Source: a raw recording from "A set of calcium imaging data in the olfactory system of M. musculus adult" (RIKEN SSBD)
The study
In vivo two-photon GCaMP imaging of the adult mouse olfactory system (sensory neuron cell bodies, their axon terminals in glomeruli, and mitral/tufted cells), comparing activity during nasal airflow and during odors at several dilutions.

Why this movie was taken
It is one recording of many, not chosen for what it shows, and may be uneventful. It is an increased-airflow trial; the record also describes a benzaldehyde 1:2000 trial with the same strip size and timing. It films olfactory bulb glomeruli, with signal inferred to come from mitral/tufted cell dendrites; the GCaMP variant is not recorded. Artificial sniffing runs at one cycle per 0.6 s (inferred). Airflow rates and stimulus times are not recorded; onset at about 43 s is inferred from sampled trials of the series, and no offset is given. Both panels show the same 493 x 24 µm strip. Top: fluorescence (gray). Bottom: dF/F against the mean of 36-41 s; black no change, red +30%, yellow +80%, white +150% or more, blue -25%, cyan -50%. 265 frames, 0.105 s apart, each the mean of 3 scans, cover 36.0-63.8 s of a 70 s recording. The dF/F is blurred (4 µm); there is no motion or bleaching correction, so movement or drift can appear as color.

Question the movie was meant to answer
Does glomerular calcium signal change when nasal airflow is increased, and if so where, when and in which direction?

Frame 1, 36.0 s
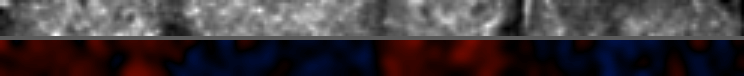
The strip crosses about four olfactory bulb glomeruli, the neuropil balls where sensory axons sharing one odorant receptor meet the apical dendrites of their own mitral and tufted cells. GCaMP, probably in those dendrites, fills four textured domains. The darker gaps between them are probably juxtaglomerular cell bodies, neuropil without the indicator or, at the sharp dark slit between the third and fourth, a capillary.

Inhaled air normally drives sensory axons to release glutamate, and dendritic calcium rises with synaptic input and spiking, while periglomerular and short-axon cells restrain it. Work elsewhere shows that many olfactory sensory neurons also respond to airflow itself, so stronger flow could excite some glomeruli and, through lateral inhibition, suppress others. The trial tests this against a steady artificial sniff.

At this moment the network is in its ongoing, pre-stimulus state. The first and third glomeruli sit modestly above their own baseline mean, and the second and much of the fourth slightly below. Because the differences largely follow glomerular borders, they probably reflect each glomerulus's own fluctuating input, perhaps at different sniff phases, though one frame cannot exclude slight tissue movement. This frame lies within the baseline window, so these deviations show resting variability, not an airflow response.

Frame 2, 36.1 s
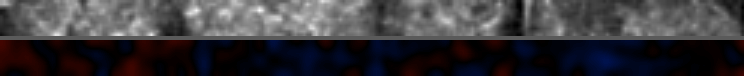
The glomeruli remain in their resting state, and their deviations from baseline shrink within a tenth of a second. The third glomerulus loses most of its modest elevation and is now a patchwork near its mean. The second moves back toward its mean from below, while the first keeps scattered raised patches and the fourth stays slightly low.

The third glomerulus's fall is spread across the whole neuropil ball, so its dendrites are probably clearing a small sniff-linked or spontaneous calcium rise through pumps and buffering. That is fast for GCaMP, whose fluorescence often takes a few tenths of a second or more to decay, but a drop of only several percent can show the start of such a decay. Sideways movement between these two frames is only about 0.1 µm, too little to dim a whole glomerulus, although a small depth change cannot be ruled out.

The remaining patches follow glomerular borders less well, as expected when each average lies near zero and pixel noise dominates. A sniff rhythm would have to recur about every 0.6 s, which two frames cannot test.

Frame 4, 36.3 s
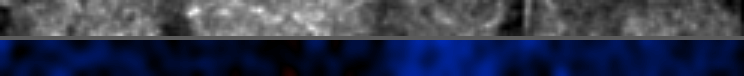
The glomeruli are probably between bouts of excitation, with dendritic calcium draining in most of them, the third above all. Its signal has fallen in every frame since the movie began, from slightly above its mean to clearly below across nearly the whole glomerulus. The first has also lost its raised patches, the fourth has dipped moderately, and the second stays nearest its mean.

A decline over about 0.3 s fits GCaMP decay as pumps and buffers clear calcium after glutamate input ends, possibly in the trough between artificial sniffs. Inhibition by periglomerular cells could deepen it, but nothing here shows that.

The second glomerulus's bright features and the edge of the dark slit stay in place, arguing against a large sideways shift, though a small depth change could still dim the strip unevenly. Recovery within the next sniff cycle would favour rhythmic input. This is still baseline, before the inferred airflow increase.

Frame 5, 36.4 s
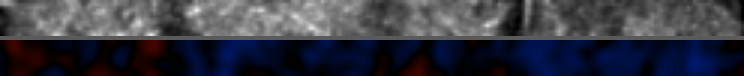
The glomeruli are still fluctuating around rest, but no longer together. The third rebounds from clearly below its mean to a patchwork close to it, and the first regains scattered raised patches. The second slips slightly below its mean, while the fourth stays low.

A fresh burst of sensory glutamate could raise dendritic calcium this fast, since GCaMP brightens more quickly than it fades. The first and third glomeruli were also the elevated pair at the start, so they may share a sniff phase. They begin to recover about 0.4 s after that first frame, so a full 0.6 s cycle has not yet been seen.

Tissue movement is a weak rival. The neuropil texture is retained and the tissue has shifted sideways by only about 0.1 µm since the previous frame, too little to lift a whole glomerulus. The patchiness is what an average near zero looks like under pixel noise. A small depth change remains possible, but the rebound of two separate glomeruli while the fourth stays low fits neural input better. All of this remains baseline variability.

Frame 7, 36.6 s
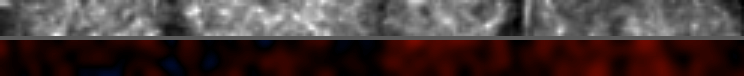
The glomeruli have probably begun a new wave of excitation, with dendritic calcium rising in a staggered order. The third rises first, across nearly its whole area, together with much of the first. The fourth stays near its mean about 0.1 s longer, then rises broadly. By now the first is fading, the third remains raised, and the second has only climbed from below its mean to about its mean or slightly above.

Such offsets would fit sensory axons delivering glutamate to each glomerulus at its own sniff phase. The fuller rise of the first and third comes about 0.5 s after the opening frame, close to one sniff, and their early lead over the fourth resembles that frame's pattern. One partial repeat cannot establish a rhythm.

The dark slit and many bright features hold position, so sideways movement is a weaker explanation, but a depth shift remains possible. The rises are still well below +30% and belong to baseline, not increased airflow.

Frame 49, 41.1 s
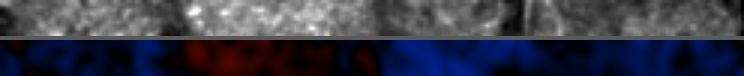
The glomeruli are still in their resting, sniff-driven state, and the rhythm I suspected now looks real. The third glomerulus has pulsed once per 0.6 s sniff throughout this interval. In the last cycle it rises from clearly below its mean to above it within about 0.2 s, then sinks back below by now, and the first follows in step. The fourth keeps the same rhythm about 0.1 s later, though in this cycle it barely exceeds its mean. The second has only a small, irregular ripple: in this cycle it dips as the others peak and rises as they fall, but its timing changes from cycle to cycle.

The first, third and fourth probably receive sensory glutamate at their own phases of the artificial sniff, and their mitral and tufted dendrites clear calcium between pulses. Receptor-specific airflow or odor sensitivity could set these phases; inhibition by periglomerular or short-axon cells might sharpen them. The second's axons are probably little driven by the resting airflow. Sniff-locked sideways movement is below 0.1 µm, so it cannot make whole-glomerulus pulses, though a tiny depth oscillation is not excluded.

The swings remain below about 30%, with no lasting shift and before the inferred airflow increase. A later response must therefore change the cycle's size, phase or average.

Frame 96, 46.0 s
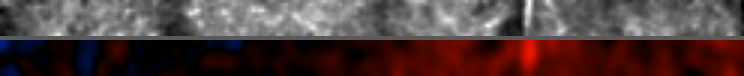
A strong volley of excitation has reached three of the four glomeruli, as expected if increased airflow, inferred to begin near 43 s, adds sensory drive. It arrives on a single sniff: at 43.7-43.8 s the third jumps to about +30% and the first to about +20%, roughly twice their resting peaks, and 0.1 s later the fourth reaches about +40%, several times its own. The second gives only a small, late rise near 44.4 s.

The responses then part. The first is back in its resting oscillation by about 45.2 s. The third's whole cycle is lifted, then eases, so it now falls only to about its mean between pulses. The fourth holds its peak for two sniffs and declines, but in the latest cycle it still peaks at 45.6-45.7 s and stays above baseline at its trough. In the fourth, calcium probably accumulates because its dendrites do not clear it between pulses.

Stronger flow probably recruits mechanosensitive or more flow-responsive sensory axons to particular glomeruli; about half of glomeruli respond to airflow in other rodent work (PMC13116878). There is no sustained suppression to suggest strong lateral inhibition.

A thin process beside the dark slit remains most elevated. It could be an active dendrite, but the tissue shifts sideways by about 0.5 µm as the response begins, which at such a sharp edge could exaggerate the rise. That shift cannot explain glomerulus-wide jumps that differ from neighbour to neighbour.

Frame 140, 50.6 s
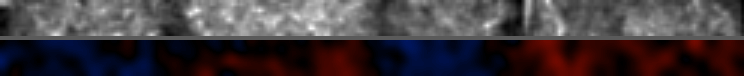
The average excitation of the third and fourth glomeruli has relaxed, while their sniff-locked pulses persist. The fourth, which earlier stayed raised even at its trough, now dips below its baseline mean at 50.1-50.2 s before peaking at 50.4-50.5 s. The third still surges strongly at 50.3 s but falls clearly below its mean on either side, so its dendrites again clear calcium between pulses. The calcium accumulation I proposed in the fourth was therefore transient.

If flow is still high, sensory axons may have adapted or released less glutamate, or periglomerular feedback may restrain the dendrites. Flow may also have returned to rest, since no offset is recorded.

The firing order persists, with the third leading, the first close behind, then the fourth and finally the second. This again favours glomerulus-specific input. The shared low at 50.1 s could include a depth shift. Tissue beside the dark slit stays raised even then, perhaps from slight drift, but its thin process has lost its extreme elevation.

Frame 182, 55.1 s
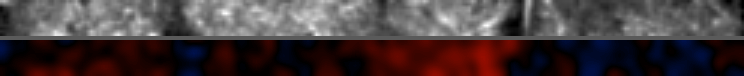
The third glomerulus continues to pulse on every sniff from a slightly raised level, while the fourth has settled to nearly its resting oscillation. In the latest cycle the third peaks at 54.5 s at about +15%, a little above its resting peaks, falls below its mean by 54.8 s and surges again at 55.1 s, one 0.6 s sniff later. Its swing is about as large as at rest, so what remains of its response is a small lift of the whole cycle, not stronger pulses. The fourth rises only modestly at 54.6-54.7 s and dips below its mean by 55.0 s.

The third's rapid upstroke, within 0.1-0.2 s, and slower fall over 0.3 s suit a synchronous burst of sensory glutamate followed by calcium clearance. A trough below a mean that itself includes pulses need not mean inhibition. Its axons may remain slightly more driven by flow while the fourth's input has adapted, though unrecorded offset timing leaves this a guess.

The first still pulses with the third. The second, usually weak, produced a burst of its own at 51.1 s, reaching about +12% as the fourth also pulsed more strongly, and then fell back; a brief change in shared input could explain it. Tissue beside the dark slit is again near baseline at its troughs. From about 52 s the fine neuropil texture begins to change in all four glomeruli, as though the imaging plane were slowly drifting, so small changes in level need more caution.

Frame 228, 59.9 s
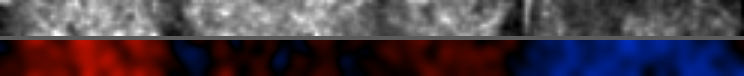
The glomerular network switches to a different balance at about 56 s: the first glomerulus becomes excited while the fourth falls below rest. After a last stronger pulse in the fourth at 55.8 s, the first begins to climb at 56.3 s and by 57.6 s peaks near +20%, while the fourth steps down between 56.1 and 57.3 s to about 10% below its mean. Both then hold. In the latest sniff the first stays above its baseline mean throughout, peaking near 59.4 s, and the fourth stays below it with only a shallow oscillation. The third keeps pulses of nearly its usual size on a lower average, with deeper troughs, and is already recovering. The second remains near its mean.

The first's sensory axons probably deliver more glutamate per sniff, or its dendrites have been released from inhibition. The fourth could have lost tonic drive through adaptation or an unseen airflow offset, or could be held down by short-axon and periglomerular cells. The near-simultaneous switch suggests a common trigger, such as airflow ending, but a drop in fluorescence does not prove inhibition.

Uniform bleaching cannot explain opposite shifts. Depth drift is a serious rival: the slit stays within about 0.5 µm, but the fine neuropil texture changes in all four glomeruli, most completely between 56 and 58 s, just as the levels switch. The changes do stop at glomerular borders, and the second's texture changes as much with almost no change in brightness, so drift need not be the cause.

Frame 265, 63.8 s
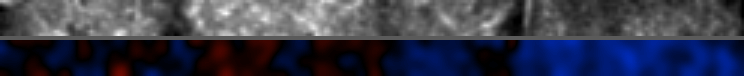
The first glomerulus has gradually lost its extra excitation. It stays above baseline at every sniff until about 62 s, its average sinking as the pulses continue, and it again oscillates near its baseline mean, rising only modestly at 63.5-63.7 s. Its excited episode therefore lasted about six seconds. A temporary increase in sensory drive or release from inhibition could explain it. The neuropil texture does not return to its earlier pattern as the first recovers, so reversing depth drift is not why it declines.

The third has regained its resting average and still receives a sniff-locked burst: its calcium rises abruptly at 63.5 s, peaks modestly at 63.6 s and falls below its mean by 63.8 s. The second sinks slightly, then gives a small rise near 62.5-63.1 s that outlasts a single sniff. The fourth stays below its mean throughout, least so at 63.6-63.7 s, so sensory input probably still reaches it on a lower calcium level. Adaptation, lost tonic drive or periglomerular inhibition could cause this, but so could local depth drift, because its texture also remains altered.

Overall, the first, third and fourth glomeruli rose after the inferred airflow onset, the first only briefly. Near 56 s the first rose again as the fourth dropped below rest. With one trial and no recorded offset, these late changes cannot be tied firmly to airflow.

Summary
Sensory axons sharing one odorant receptor excite mitral and tufted dendrites in each glomerulus, where GCaMP probably reports dendritic calcium. At rest (36-43 s), the third glomerulus pulses with every 0.6 s sniff, the first in step with it and the fourth about 0.1 s later. The second has only a small, irregular ripple.

On one sniff at 43.7-43.9 s, calcium jumps in three glomeruli: to about +40% in the fourth, +30% in the third and +20% in the first. The first is back to rest by about 45.2 s. The fourth decays over about five seconds and then pulses near rest. The third's average eases to about +5%, where it stays until about 55 s, with pulses of nearly resting size. The second shows only small, brief rises, the largest at 51.1 s. At about 56 s the balance switches. The first rises again, by up to about 20%, and returns to rest over 60-63.5 s. The fourth steps to about 10% below baseline by 57.3 s and stays there, still faintly pulsing. The third dips on average until about 60 s. The fine neuropil texture also changes between about 52 and 58 s and does not recover, which suggests depth drift.

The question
Yes for the onset. Calcium increases abruptly at about 43.7 s, close to the inferred airflow onset, in the fourth (largest, lasting seconds), third (smaller, mainly a lift of the whole cycle) and first (about 1.5 s). The fourth's jump is at least three times its resting pulses. The second barely responds. No suppression accompanies onset. A sideways tissue shift of about 0.5 µm occurs then, too small to produce glomerulus-wide rises. Late changes go both ways: from about 56 s the first increases and the fourth decreases. They may mark airflow ending, since in the benzaldehyde trial of this field several glomeruli change at about 55 s, but they coincide with the texture change. Airflow timing is inferred and this is one trial, so cause remains unproven.

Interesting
1. The fourth's response fades within seconds while its pulses continue. Sensory axons may adapt, as proposed for habituation to prolonged odor (PMC4585128), or periglomerular feedback may reduce glutamate release. I am fairly sure of the decay, unsure of its cause. Imaging axon terminals and dendrites together, with and without GABA-B blockade, could separate these.

2. Near 56 s the first rises for about six seconds as the fourth drops below rest. Release from inhibition with airflow ending, lost tonic input or tissue drift could contribute. The first's recovery while the texture stays altered argues against drift alone there; the fourth never recovers, so drift remains a serious rival. Recorded airflow timing, varied stimulus durations and a calcium-insensitive reference fluorophore would test it.

3. Neighbouring glomeruli differ in how they follow the sniff: the first and third together, the fourth about 0.1 s later, the second hardly at all. Receptor-specific airflow sensitivity and timing or lateral inhibition could set this. I am confident of the order of the first three, which recurs throughout; sniff-locked sideways motion is under 0.1 µm. Changing the sniff period, pausing airflow and imaging sensory terminals would help.

